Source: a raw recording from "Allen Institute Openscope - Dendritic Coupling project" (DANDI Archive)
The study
The authors image awake, head-fixed mice, free to run on a wheel, at two depths of visual cortex at once with a dual-beam two-photon mesoscope, to compare distal apical dendrites with the cell bodies below as visual input matches or violates learned patterns.

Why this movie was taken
It is one of many recordings, not chosen for what it shows, so it may be uneventful. Female mouse 621603 (Rbp4-Cre;Camk2a-tTA;Ai93, 166 days), lateromedial visual area; GCaMP6f in layer 5 pyramidal neurons (brighter when calcium rises). Left panel: nominal depth 25 µm, aimed at apical dendrites; right: 350 µm, aimed at cell bodies. Contrast is fixed but set separately per panel; bright cells may ghost at the same spot in the other panel. Habitual forward movies: 'worms' 0.7-9.8 s, 'Touch of Evil' 10.8-19.8 s, 'flower' 20.8-29.8 s, 'worms' 30.8-39.8 s, 'flower' from 40.8 s; about 1 s blank between. The mouse runs for most of the clip (2.2 s means up to 65 cm/s), slowing to 0-5 cm/s in the last 4-5 s. Motion-corrected and denoised by the authors; 3 raw frames averaged, about 0.28 s per frame; a 44.41 s excerpt. Scale not recorded; orientation may be rotated or mirrored.

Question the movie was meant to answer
How does calcium activity in each plane vary during familiar movies and running, and are the two planes related?

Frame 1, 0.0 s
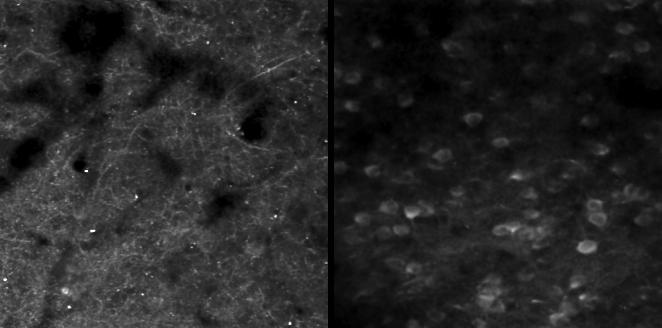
Layer 5 pyramidal neurons span the cortical depth: each soma sends an apical dendrite up to layer 1, where it branches into a tuft. Feedback from higher areas and neuromodulatory input reach the tuft, while much of the feedforward and local drive arrives nearer the soma. In other studies, back-propagating spikes carry somatic activity into the tuft and dendritic calcium spikes can drive bursts at the soma, so the two compartments may act together or partly apart. The experiment asks how each varies as a running mouse watches familiar movies. The planes need not contain matched parts of the same cells.

At this moment the screen should be blank, just before 'worms' begins. The superficial plane holds a dense mesh of thin neurites, with a few longer dendritic segments standing out, interrupted by dark gaps that are probably blood vessels. In the deep plane, most somata are dim rings, because GCaMP6f fills the cytoplasm and is largely excluded from the nucleus, a sign of healthy cells. A few somata are brighter, some at one edge, perhaps where a dendrite leaves. One frame cannot separate high calcium from strong expression, so this serves as the baseline: most somata look quiet, with no obvious population-wide event.

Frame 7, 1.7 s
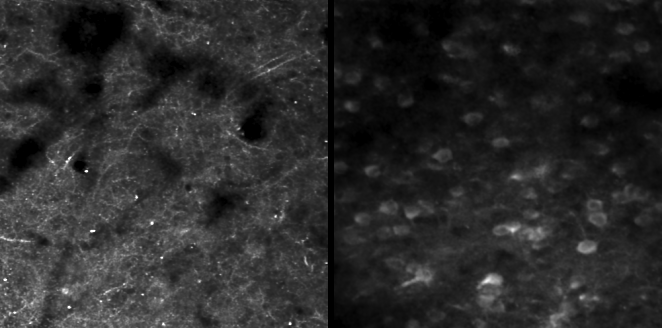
Individual layer 5 neurons fire at different times rather than together. One soma in the middle of the deep plane brightens by 0.3 s, before 'worms' starts, and is fading by 1.4 s. A soma deeper in the cluster jumps within one frame at 1.1 s and stays bright, and another, with a process attached, lights up only at 1.7 s. A fast rise and slower fall is what GCaMP6f reports after a short burst of spikes, as calcium enters through voltage-gated channels and is then cleared. One edge-bright soma from the baseline dims, so part of its signal was calcium, while most somata stay steady.

In layer 1, several separated dendritic segments brighten from about 1.4 s, including one beside a vessel. They could be branches of one tuft carrying a shared event, or several cells. They follow movie onset and the 1.1 s somatic event, but one occurrence cannot show that either caused them.

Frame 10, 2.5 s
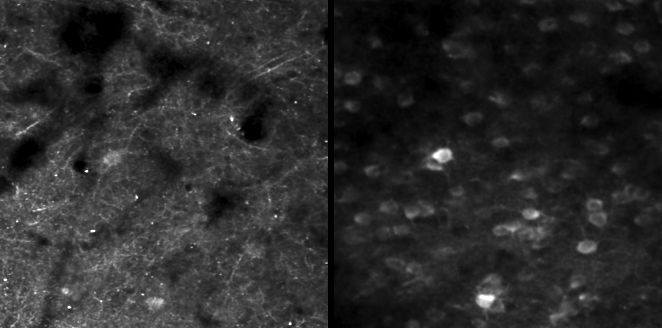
Activity passes to a different few layer 5 neurons while 'worms' plays. The soma that jumped at 1.1 s and the one with a process both fade by 2.2 s, as calcium is cleared and GCaMP6f releases it. In that same frame a soma touching the first flares, and another brightens enough to show a thin process, probably a dendrite sharing its calcium rise. At 2.5 s a previously dim mid-field cell reaches high brightness within one frame, probably after a burst of spikes. The crescent beside it rises too, either a co-active neighbour or spilled fluorescence. Most somata stay steady, so the response is sparse, not a general effect of running.

In layer 1, the segments lit at 1.7 s dim within about a frame. Different ones brighten at 2.5 s, in the same frame as the mid-field cell: a straight segment between two dark vessels, a few short segments and one small spot. The sharp segments lie away from that soma, so they are not its ghost and could belong to its tuft, though one coincidence is weak evidence. The two soft, soma-sized patches do match the flaring deep cells in place and time, so those are ghosts, not evidence of somato-dendritic coupling.

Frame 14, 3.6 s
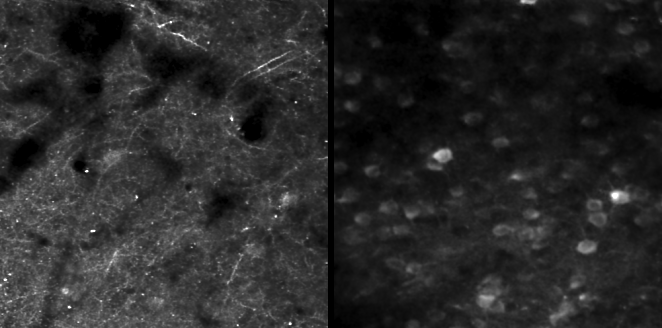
After about half a second with little new activity, both planes become active again, the deep plane about a frame ahead. The deep soma that peaked near 2.2 s has lost much of its signal by 3.1 s, while the brightest mid-field soma fades more slowly, perhaps because a few further spikes add calcium. At 3.4 s a soma at the field edge and one beside a stacked pair begin to brighten; by 3.6 s the latter is among the brightest, with fine processes showing, which suggests a burst of spikes.

In layer 1, several long dendritic segments light up along their length at 3.6 s, including a near-parallel pair that was dimmer just before. This spread suggests a regenerative event, or back-propagating spikes, more than single synaptic inputs. The straight segment that lit with the mid-field soma at 2.5 s has meanwhile dimmed. The two somata start rising a frame earlier, but one coincidence cannot separate coupling, shared input or chance. The soft layer 1 patch matching the flaring soma is a ghost.

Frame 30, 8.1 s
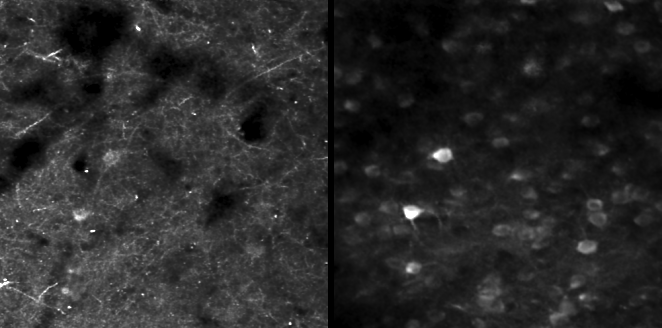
Layer 5 somata keep firing in turn while layer 1 mostly falls quiet, then both planes become active together. The long dendrites lit at 3.6 s have dimmed by 4.5 s. The mid-field soma flares again at 4.5-4.7 s, and the straight layer 1 segment and short segments that lit with it at 2.5 s brighten with it, so they may be parts of its tuft. The upper cell of the stacked pair then peaks at 5.3-5.6 s, and a low soma at 7.5 s, while almost no layer 1 segment stands out. Some somatic bursts therefore come without visible tuft events in this field, though those cells' tufts may lie outside it.

At 8.1 s the mid-field soma, back near baseline by 7.5 s, flares once more, again with its straight segment. In the same frame a previously dim pyramidal cell flares strongly enough to reveal its dendrites, probably from a strong burst, as crossed branches near a corner of layer 1 light up with other scattered segments. 'Worms' is still playing, so no movie change triggers this; shared input or chance fits as well as coupling. The soft layer 1 patches are ghosts.

The crescent stays dim beside the bright mid-field soma now, so it is probably a separate cell rather than spilled fluorescence.

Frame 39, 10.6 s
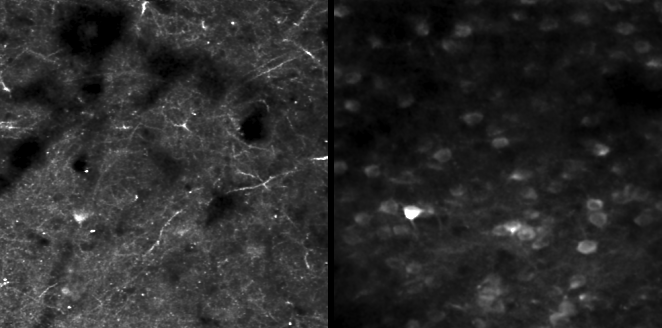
Layer 1 goes quiet, then many dendrites light up together during the blank between movies. The dendrites active at 8.1 s have largely dimmed by 8.9 s, and the mid-field soma beside the crescent is near baseline too. The flaring pyramidal cell fades more slowly, while a soma in the deep cluster at the field edge brightens briefly at 8.9 s. Somatic activity therefore continues while layer 1 is nearly silent.

The same pyramidal cell flares again at 10.1-10.3 s, and the first layer 1 segments to brighten include the crossed corner branches that lit with it at 8.1 s, so these may be part of its tuft. By 10.6 s several other long dendrites are bright, one across its branch point and into its arms, which favours a regenerative event or back-propagating spikes over isolated synaptic input. The wedge-shaped soma in the middle of the plane, bright just before and early in 'worms', now brightens again in the blank. 'Touch of Evil' is not due until 10.8 s, so its onset is an unlikely trigger; a response to the end of 'worms', anticipation, running-related input or spontaneous activity could explain this. The soft patch matching the pyramidal cell is again a ghost.

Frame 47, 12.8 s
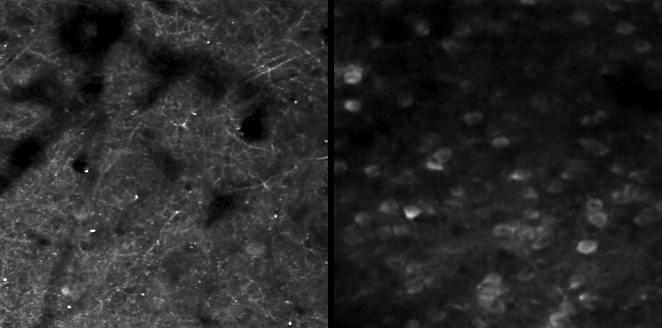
A second wave crosses layer 1 as 'Touch of Evil' starts, and then calcium clears while layer 5 somata keep firing in turn. The event from the blank is strongest at 10.6-10.9 s and weaker by 11.2 s, but at 11.5-11.7 s many segments brighten again, some new. The long branched dendrite decays unevenly: its stretch at the field edge is still bright at 11.7 s, perhaps because more calcium entered there. The near-parallel pair, probably the one active at 3.6 s, joins late, peaks near 12.0 s and fades, so these dendrites do not simply follow the wider event.

The pyramidal cell dips at 11.2 s and rises afresh at 11.5 s, with the corner branches again, so it probably fired a new burst; it then dims along with its soft layer 1 patch, supporting the ghost reading. The wedge-shaped soma stays bright to 12.0 s, then fades. Different somata flare by 11.5-11.7 s, including one at the field edge and one in the lower cluster with a process; another edge soma and the crescent, beside its dim neighbour, follow by 12.6 s. This staggered order argues against one synchronous movie-onset response, and the crescent brightening alone supports a separate cell.

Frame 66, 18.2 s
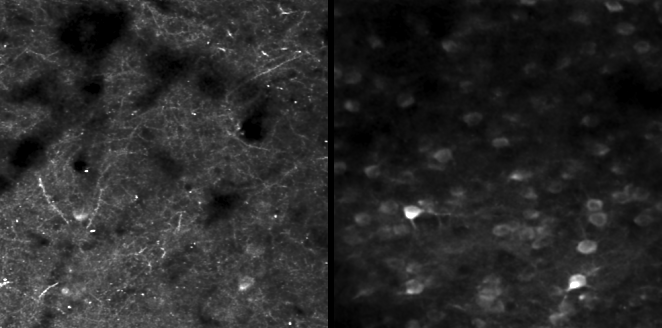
Layer 5 somata again fire in turn while layer 1 quietens, and then both planes become active together within 'Touch of Evil'. By 13.7 s the mid-field soma, a cell in the lower cluster and another higher in the field flare, as a modest set of layer 1 segments lights up at 13.1-13.7 s. These include the straight segment that has brightened with each earlier flare of the mid-field soma, which makes it more likely to be that cell's tuft. The soma stays bright at 14.5 s while that segment and the other somata clear their calcium, and the upper cell of the stacked pair peaks near 15.6 s. Layer 1 stays near baseline from about 14 to 17.9 s.

At 18.2 s the recurrently flaring pyramidal cell and another soma are bright enough to show processes, and separate layer 1 segments light up. They include the corner branches seen with this cell at 8.1, 10.3 and 11.5 s, and two long dendrites converging above it. The converging pair stayed dark during its earlier flares, so they probably belong to other cells. Soft patches there are ghosts. Repeated pairing of the corner branches with this soma hints at coupling within one cell, but shared input or a common brain state could also produce it.

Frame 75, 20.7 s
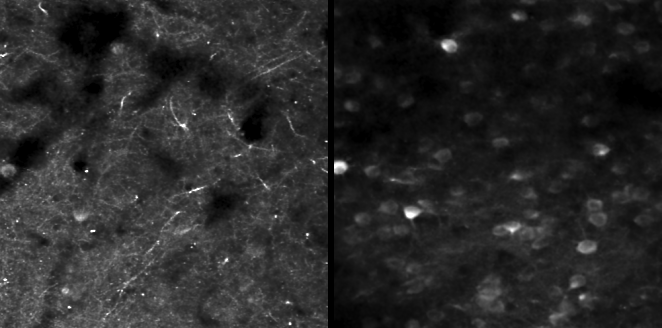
Layer 5 dendrites and somata light up together in the blank after a movie for the second time. The 18.2 s event peaks around 18.4 s, and most layer 1 segments have cleared their calcium by 19.0 s. One soma low in the deep plane fades as its small neighbour peaks, keeping the staggered order. At 19.6 s the recurrently flaring pyramidal cell fires again, and the corner branches brighten with it while most of layer 1 is quiet, which is the clearest sign so far that they are its tuft. A few segments beside a vessel brighten at 20.1 s, after 'Touch of Evil' ends near 19.8 s, and by 20.7 s many separate dendrites are lit.

The similar delay after 'worms' makes a response to movie offset, or anticipation of the next movie, more plausible, though mid-movie events and only two blanks leave spontaneous or running-related input possible. Two dim somata flare too (their soft layer 1 patches are ghosts). The wedge-shaped soma brightens for the third time around a blank, a more consistent timing than layer 1 shows.

The pyramidal cell is fading by 20.7 s, so other cells' dendrites must carry this wider event.

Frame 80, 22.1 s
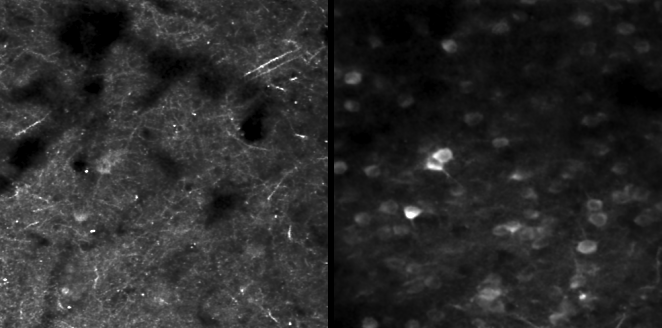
Calcium clears from one set of layer 1 dendrites and rises in another as 'flower' gets under way. Most branches lit at 20.7 s are dim by 21.2 s. The near-parallel pair then brightens at 21.8 s, joined at 22.1 s by scattered segments mostly absent from the previous event. This pair also peaked about 1.2 s after 'Touch of Evil' began, so a delayed onset response is possible, but its 3.6 s event fell at a different delay.

In the deep plane, one soma jumps at 21.2 s, peaks at 21.5 s and fades by 22.1 s. The crescent starts to rise at 21.8 s, before its ring-shaped mid-field neighbour, and both flare with a process showing at 22.1 s. This order supports two cells, now co-active, perhaps through shared input. The straight layer 1 segment lights up with the mid-field soma yet again; the soft patch there is a ghost.

The recurrently flaring pyramidal cell brightens again at 21.2-21.5 s, but its corner branches rise only weakly, so a strong somatic signal need not fill them equally each time. The wedge-shaped soma stays bright to 21.8 s, about a second into 'flower', and is fading at 22.1 s.

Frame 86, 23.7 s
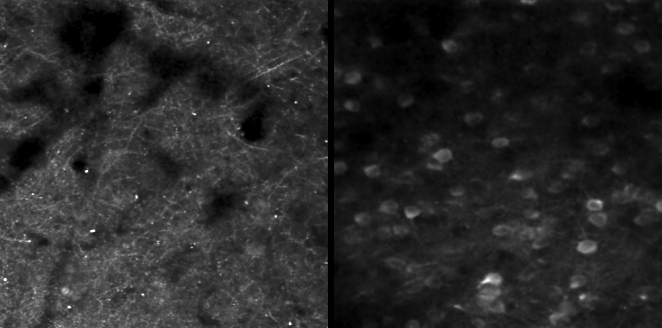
Layer 1 falls quiet while layer 5 somata continue firing in turn during 'flower'. Most dendritic segments lit at 22.1 s are dim by 22.6 s; a wavy branch holds its signal through 22.3 s, and the near-parallel pair stays faintly visible longest, perhaps because more calcium entered it. The crescent and its neighbour stay bright to 22.3 s, then fade as calcium is cleared, as does the pyramidal cell. Their soft layer 1 patches fade too, supporting the ghost reading.

In the lower cluster, one soma peaks at 22.3–22.6 s, then its upper neighbour rises at 22.9 s, dips and flares again at 23.7 s, probably from two separate bursts. An edge soma brightens around 22.9 s, and the upper cell of the stacked pair rises at 23.7 s. Only a short segment at the layer 1 field edge appears by then, so somatic activity again continues without widespread dendritic signals here. Those cells' tufts may simply lie elsewhere.

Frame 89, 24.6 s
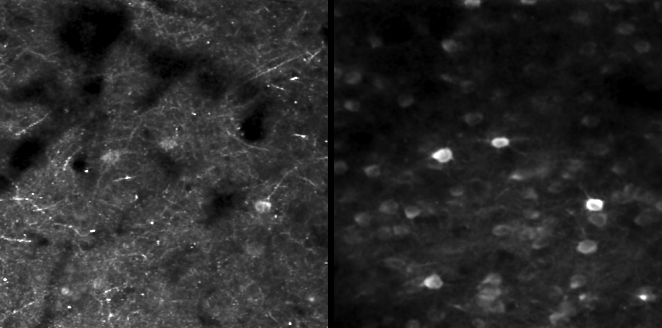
Layer 5 somata and layer 1 dendrites become active together in mid-'flower', ending the quiet spell in the superficial plane. A soma at the field edge starts to rise by 24.0 s. The upper cell of the stacked pair, still moderate then, jumps at 24.3 s, along with a previously dim soma low in the deep plane. The mid-field soma ramps over two frames, and a fourth cell flares only at 24.6 s, revealing thin dendrites on both sides, so these probable bursts overlap but remain staggered. The upper neighbour in the lower cluster meanwhile clears its calcium.

In layer 1, a few segments near one field edge brighten at 24.3 s, then many separate dendrites do by 24.6 s. Among them is the straight segment that lights with every strong flare of the mid-field soma, so part of this event is probably that cell's tuft. The soft patches match the flaring somata and are ghosts; the other sharp branches have no identified soma. The main rise starts in both planes in the same frame, so neither clearly leads, and shared input or brain state may recruit the rest. With no movie transition near, movie offset cannot explain every layer 1 event.

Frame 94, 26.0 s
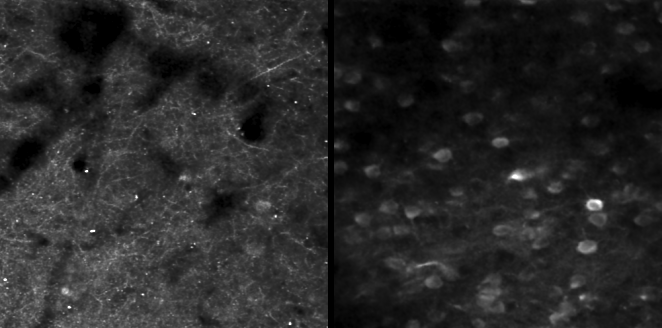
Layer 1 dendrites clear their calcium within about half a second, while layer 5 neurons keep firing in turn during 'flower'. Most branches lit at 24.6 s are weaker by 24.9 s and near baseline by 25.1 s, apart from the faintly persistent near-parallel pair. The somata decline more slowly, perhaps because more calcium entered them or a few further spikes followed.

The upper cell of the stacked pair dips at 25.1 s, then rebounds by 25.7 s, probably after another burst. As it rebounds, a tapering profile near mid-field jumps, brightening further by 26.0 s. The haze beside it had peaked earlier, around 24.9–25.1 s, so it is probably another cell out of focus. A curved process also lights up at 26.0 s above a fading soma, suggesting a dendrite of a different neuron, largely outside this plane.

Soft layer 1 patches follow the rebounding cell and tapering profile, as ghosts would. These new deep events come without widespread dendritic activity here.

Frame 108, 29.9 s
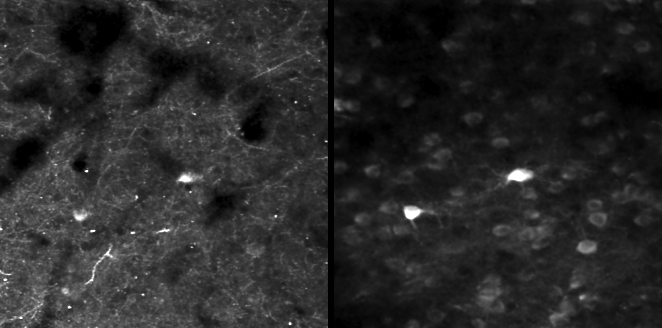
Two layer 5 pyramidal neurons fire strongly just as 'flower' ends, while a limited set of layer 1 dendrites lights up. The tapering profile dims by 26.5 s, recovers at 27.4 s and fades again. The recurrently flaring pyramidal cell, cup-shaped in these frames, brightens at 26.5 s, peaks at 26.8 s and declines over about two seconds, with layer 1 nearly silent and its corner branches dark. Both cells jump between 29.3 and 29.9 s, revealing several dendrites, so the tapering profile is a pyramidal soma. Strong bursts would explain this, and the near-coincidence suggests shared input.

Layer 1 shows only brief, isolated segments until then. By 29.9 s a branched dendrite is bright across its fork, again favouring a regenerative event or back-propagating spikes, and other segments near the field edge join it. The pyramidal cell's usual corner branches barely brighten even now, so either this burst invaded its tuft weakly or those branches are not simply its own. The forked dendrite's faint signal at 29.3 s precedes movie offset at 29.8 s, and the main rise follows too closely for an offset response to be likely; late movie content, anticipation or brain state fits better. The two soft patches are ghosts of the somata, but the sharp branches are not.

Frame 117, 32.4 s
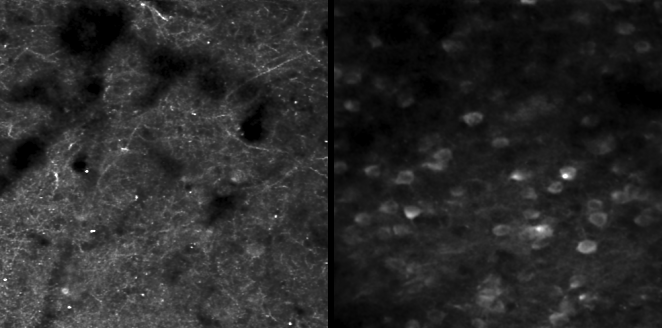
Layer 1 dendrites light up in the blank after a movie for the third time, while the two strongly active layer 5 pyramidal cells only clear their calcium. The forked dendrite lit at 29.9 s fades, and by 30.7 s at least two other long branches are bright along their length. They stay bright to 31.3 s and largely clear by 31.6 s. This rise comes within about 0.9 s of 'flower' ending, much like the delays after the previous two movies, which keeps an offset or anticipatory explanation open. Running or chance remain possible, and fewer branches join this time. The wedge-shaped soma, bright around the three earlier blanks, stays dim in this one, so the two planes do not share one transition signal. No comparably strong new somatic flare accompanies the onset, so these tufts probably belong to cells outside the deep field, or the event stayed dendritic.

During 'worms', somata take turns again: an edge cell from 31.3 s, the mid-field soma and crescent weakly at 31.6 s, then by 32.4 s a soma with a bright focus and a different small focus among the clustered somata, as different layer 1 segments brighten.

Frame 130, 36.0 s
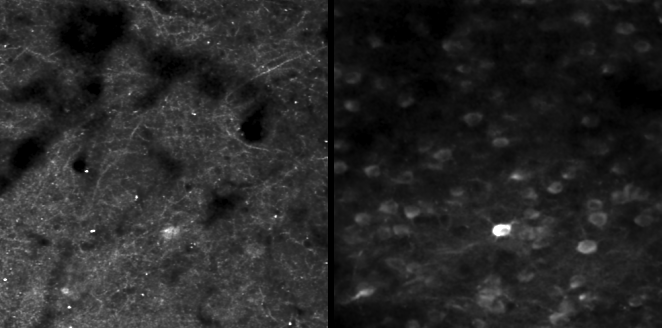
A layer 5 neuron fires in at least two probable bursts during 'worms', while layer 1 stays mostly quiet. This soma, still modest at 34.1 s, rises at 34.4 s and peaks at 34.6 s, has partly cleared its calcium by 35.5 s, then flares harder at 36.0 s, revealing fine processes at its margin. That renewed rise needs fresh calcium entry, so slow GCaMP6f decay alone cannot explain it. The soft layer 1 patch brightens with each flare, as its ghost would.

Other somata take turns: the one with the bright focus fades after 33.5 s, as its lower neighbour flares at 32.7 s and again by 34.9 s. A thin process lights up at 34.9 s, perhaps a dendrite of an unseen cell, and an elongated edge profile follows at 36.0 s.

In layer 1, the dendrites lit at 32.4 s peak at 32.7 s and mostly dim by 33.0 s. One long segment beside a vessel then dominates layer 1 at 33.5-33.8 s and is gone by 34.1 s. Branch-specific events are rare in layer 5 tufts of primary visual cortex (PMC6974354), so its sister branches may simply lie outside this thin plane. No widespread layer 1 event accompanies the strongest somatic flare, and layer 1 is silent at 36.0 s.

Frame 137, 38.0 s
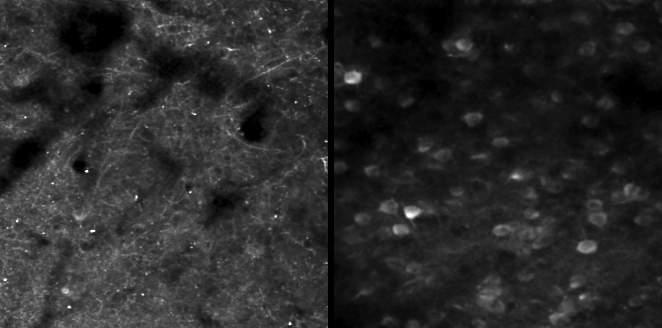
The strongly bursting layer 5 neuron recovers during 'worms', and firing passes to other cells as two short dendritic events cross layer 1. The neuron stays bright to 36.3 s, then clears most of its calcium by 37.4 s, and its layer 1 ghost fades with it. The elongated edge profile peaks slightly later, at 36.3-36.6 s, then fades too.

By 37.4 s the recurrently flaring pyramidal cell starts to rise and one of a pair near the field edge has brightened, while several separate layer 1 segments light up. Those segments have largely dimmed by 37.7 s, when the pyramidal cell peaks and shows a process, so it probably kept spiking while the dendrites cleared. Thin dendrites have a large surface for their volume, which may also speed clearance. Its corner branches stay dark, as at 26.8 s, so this moderate flare may not have invaded the tuft. At 38.0 s its lower neighbour brightens, an edge soma peaks, and a different set of dendrites lights up. Both planes are active together again, without a movie transition, but neither the order nor the cells involved establish coupling.

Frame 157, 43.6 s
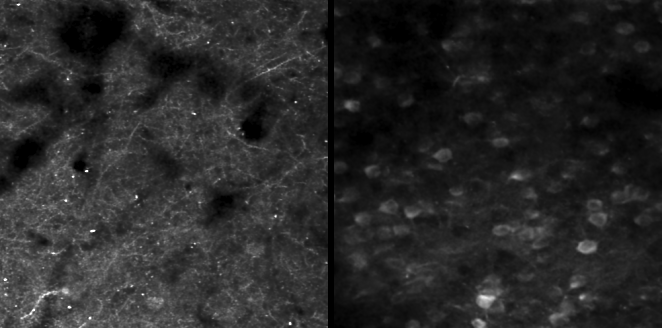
Layer 5 somata keep taking turns as the mouse slows, while layer 1 is mostly quiet until one long branch lights up. The recurrently flaring pyramidal cell brightens again at 38.8 and 39.9 s. A low soma flares at 38.8-39.1 s and clears by 39.9 s, and a soma beside the pyramidal cell flares strongly at 39.1 s. The upper stacked cell then fires briefly. The wedge-shaped soma begins to rise at 39.4 s, just before 'worms' ends, is bright from 39.9 s and stays so to 41.6 s, probably through repeated spiking, while layer 1 is almost silent. It was bright around the blanks near 0, 10 and 20 s too, so a signal tied to movie transitions, perhaps anticipation, is plausible for this cell.

A few layer 1 segments near the field edge are lit at 39.7-39.9 s, but they start before 'worms' ends at 39.8 s, and layer 1 is quiet at 40.8 s. No strong event like those after earlier movies appears, which weakens the offset explanation for layer 1; slower running may also matter.

At 43.3-43.6 s a beaded dendrite is bright along its length, which suggests a regenerative event whose other branches may lie outside the plane. Two low deep somata flare too, one peaking at 43.3 s; the soft layer 1 patch is a ghost of one, but the sharp branch has no deep counterpart.

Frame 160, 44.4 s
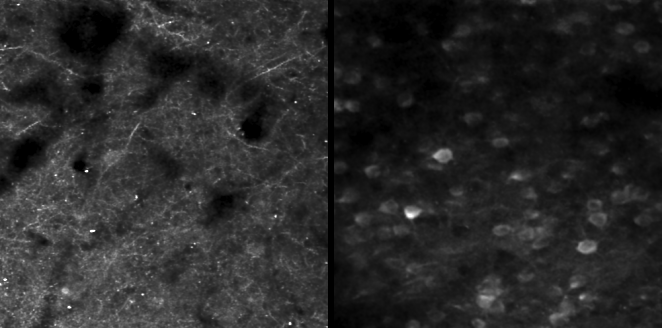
Layer 5 dendrites and somata become active together once more, although the mouse has slowed to 0-5 cm/s, so fast running is not required for events spanning several branches. The beaded dendrite and the two low somata lose signal from 43.9 s as calcium is cleared. In that frame, a long layer 1 branch, a straight mid-field segment and a short one beyond a vessel light up. The short one fades by 44.1 s and the others by 44.4 s, when branches in another part of layer 1 brighten.

The recurrently flaring pyramidal cell starts rising at 43.9 s, peaks at 44.1 s and has lost about a third of its signal by 44.4 s. The mid-field soma jumps at 44.4 s, and the straight segment between dark vessels that has accompanied its earlier flares brightens with it. Each has a soft layer 1 ghost, but these sharp branches are not ghosts.

'Flower' is about 3 s in, so no movie transition explains this. Across the clip, activity in the two planes rises and falls together more than shifted timing would produce, and the mid-field soma is matched by the same few layer 1 segments at each strong flare. That fits somato-dendritic coupling in at least one cell, though only tracing the dendrite could prove it.

